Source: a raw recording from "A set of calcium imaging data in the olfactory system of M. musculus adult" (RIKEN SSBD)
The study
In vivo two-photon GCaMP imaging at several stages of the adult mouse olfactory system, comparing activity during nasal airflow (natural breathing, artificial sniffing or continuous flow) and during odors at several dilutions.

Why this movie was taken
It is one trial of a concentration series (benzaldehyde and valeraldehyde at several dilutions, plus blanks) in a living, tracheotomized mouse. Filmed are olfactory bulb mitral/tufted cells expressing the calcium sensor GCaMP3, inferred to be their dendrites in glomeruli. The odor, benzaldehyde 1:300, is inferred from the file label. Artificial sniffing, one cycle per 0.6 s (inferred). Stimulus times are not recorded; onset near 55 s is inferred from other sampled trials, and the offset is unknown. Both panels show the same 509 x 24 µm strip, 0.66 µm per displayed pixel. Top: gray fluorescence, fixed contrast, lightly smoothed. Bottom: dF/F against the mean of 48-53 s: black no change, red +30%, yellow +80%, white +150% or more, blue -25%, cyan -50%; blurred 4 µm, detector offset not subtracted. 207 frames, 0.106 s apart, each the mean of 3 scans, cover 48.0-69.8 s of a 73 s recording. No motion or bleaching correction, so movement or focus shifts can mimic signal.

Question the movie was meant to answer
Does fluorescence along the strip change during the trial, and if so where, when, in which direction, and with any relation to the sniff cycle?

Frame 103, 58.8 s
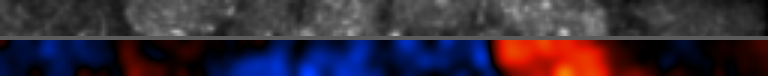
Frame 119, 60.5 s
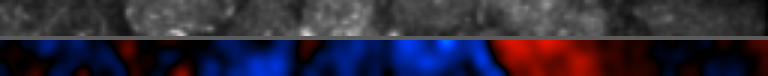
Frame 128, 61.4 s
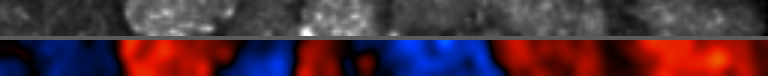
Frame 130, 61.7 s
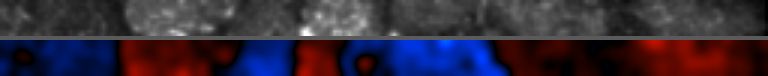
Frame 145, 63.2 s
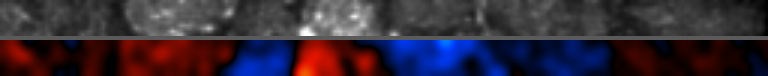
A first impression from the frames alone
Strong odor drive leaves over 11 s of deep undershoot and abolishes the neighbour's airflow rhythm. Frames: about +130% and +105% at 55.4-56 s turn to -10 to -18% by about 58.5 s. That level holds to 69.8 s, about 8 s after the probable odor offset, while the mid-strip glomerulus between them rises to about +30%. Per the notes, the neighbour's pulse falls from about 14% to about 1%, and the blank trial has no such undershoot. GCaMP3 unbinding takes a fraction of a second, so the sensor cannot explain the duration. Inference: adapted sensory axons, long presynaptic or dendritic inhibition, or hyperpolarization that removes tonic calcium. Losing mean and rhythm together fits best with lost sensory input, since airflow and odor use the same receptor neurons.

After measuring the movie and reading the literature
Two strongly odor-driven glomeruli stay quiet for seconds
In one mouse, two patches of the brain's smell center that odors excited strongly then fell below their resting brightness and stayed dim and nearly flat for seconds after the odor probably ended, while other patches resumed pulsing with the airflow; the cause was not tested.

First, what could not be tested. Deciding why these glomeruli go quiet needs sensory-axon or glutamate imaging, drugs, a reference label, repeats and more mice; none is available. A test for graded dependence on response size within each glomerulus fell just short (mean rho -0.34, p=0.052).

What is seen. Each glomerulus collects input from one type of smell-sensing neuron, and most in this strip pulse at about 1.67 Hz with the artificial sniffs. With benzaldehyde 1:300 two glomeruli brighten two- to threefold, fall below resting level by about 58.5 s, probably while odor is still on, and stay low nearly to the end. After undoing display gamma they sit at -24 to -32%; the original scale may be nearer -14 to -20%. The neighbour's airflow pulse falls from 12-14% to 0.2-0.6%. The stronger glomerulus never had much pulse. The glomerulus between them keeps pulsing, so airflow, laser and sensor still work. Averaging, blur and excerpting alter depth, not this contrast; slow axial movement is unlikely but has no reference label to exclude it.

Counts. At 62.4-64.8 s, after the inferred odor end, the two named glomeruli are low and flat in 8 of 8 odor trials and 0 of 2 in the blank. By the last seconds 5 of 8 remain so; the others have partly or fully recovered. Among five other strongly excited glomerulus-trials only one is quiet. Among fifteen weakly excited ones none is. The same rule flags one of seven glomeruli in the blank, near threshold.

A contrast, with limits. Five weakly excited cases that were quiet during odor had all regained rhythm by 62.4-64.8 s; six of seven strongly excited quiet cases had not. But the six all come from the two named glomeruli. The seventh, the large right glomerulus with valeraldehyde 1:100, rebounds strongly. So identity may matter as much as excitation.

What it means. Lost sensory drive through adaptation is my leading inference (about 50%); long inhibition inside the glomerulus follows (about 28%). The reader's argument from joint loss of mean and rhythm fails, because weakly excited glomeruli also lose both. Some glomeruli recover and decline again, which simple adaptation does not predict.

Known or new. PMC8059884 already reports biphasic responses and suppression shared by glutamate; PMC8474650 reports rare post-odor suppression and adaptation within the bulb; PMC4585128 reports minutes-long peripheral habituation. What remains is a seconds-long loss of airflow rhythm in two glomeruli of one mouse. The likely source paper and Lecoq et al. 2009 could not be read.

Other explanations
1. Long inhibition within the glomerulus (periglomerular GABA on dendrites, or presynaptic GABA-B/D2), about 28%. For: glomerulus-specific; renewed quieting suits a circuit cause. Against: must last 8 s or more. Not tested.
2. Intrinsic mitral/tufted hyperpolarization or calcium extrusion after firing, about 10%. For: follows large responses. Against: must last about 10 s and remove the tuft rhythm.
3. Lateral inhibition from other glomeruli after odor, about 8%. For: unexcited glomeruli go quiet during odor; renewed declines. Against: 5 of 5 unexcited quiet cases end by 62.4-64.8 s.
4. Optical or processing artefact, about 4%. The strip excerpt, 3-scan averaging, spatial blur, clipping and unknown offset change depth, but cannot readily quiet two glomeruli while neighbours pulse; sampling at 9.4 Hz resolves 1.67 Hz. Main-movie shift is at most 0.75 px. Slow axial movement of single glomeruli has no reference label to exclude it.
Modifier: lingering odor after valve closure; no stimulus record. Sensor decay alone cannot explain it, since the same sensor reports rhythm nearby.

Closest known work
Nearest opened: PMC8059884, glutamate and M/T calcium imaging in mouse glomeruli. Same: biphasic excitation-suppression exists (3.5% of pairs for glutamate), adaptation can strengthen with concentration, M/T suppression often shared by glutamate and possibly due to sensory adaptation. Differs: passages read do not describe a seconds-long post-odor loss of airflow rhythm.
PMC8474650 (opened): input versus M/T glomeruli; off-activity followed by suppression in 2/500; output adapts more than input, which favours a bulb contribution. Differs: most return to baseline.
PMC4585128 (opened): 30-s odor reduces later M/T responses for minutes, attributed to peripheral input. Differs: tests odor responses, not resting level or rhythm.
PMC7378796 (opened): sniff-locked activity; no such aftermath in passages read.
PMC11908152 (opened): concentration-dependent glomerular suppression.
PMC7335155, PMC5719977, PMC3027679, PMC6397952, PMC3610170, PMC5517565 (opened): related, no match in passages read.
Not readable: Lecoq et al. 2009 (PMC6666444), probably closest on mechanism; Pirez and Wachowiak 2008 (PMC2566846). Patterson et al. 2013 was not read.
Left as new: the post-odor loss of airflow rhythm in two glomeruli, set against prompt return in unexcited ones.

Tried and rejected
Rejected claims: joint loss of mean and rhythm as proof of lost input (unexcited glomeruli show it); persistence beyond 11 s as a rule (5 of 8 still quiet late); 'excited glomeruli stay silent' as a rule (1 of 5 outside the named two); graded dependence on response size (within-glomerulus p=0.052). In the first, unfiled draft I stated the excited-versus-unexcited contrast too generally and said the blank had no quiet windows; a stricter sliding detector found none but the count rule finds 1 of 7.
Artefact checks: motion at most 0.75 px in the main movie, tracking bright glomeruli; up to 1.85 px in valeraldehyde 1:100. Pre-odor baselines do not decline progressively across the files, against bleaching. Assumed offsets of 0.05-0.2 reduce depth to -13 to -20% (strong) and -19 to -27% (neighbour) but keep the sign.
Tests that could not be run: axon-terminal or glutamate imaging, reference label, GABA block, recording past 73 s, repeats of each dilution, other mice.

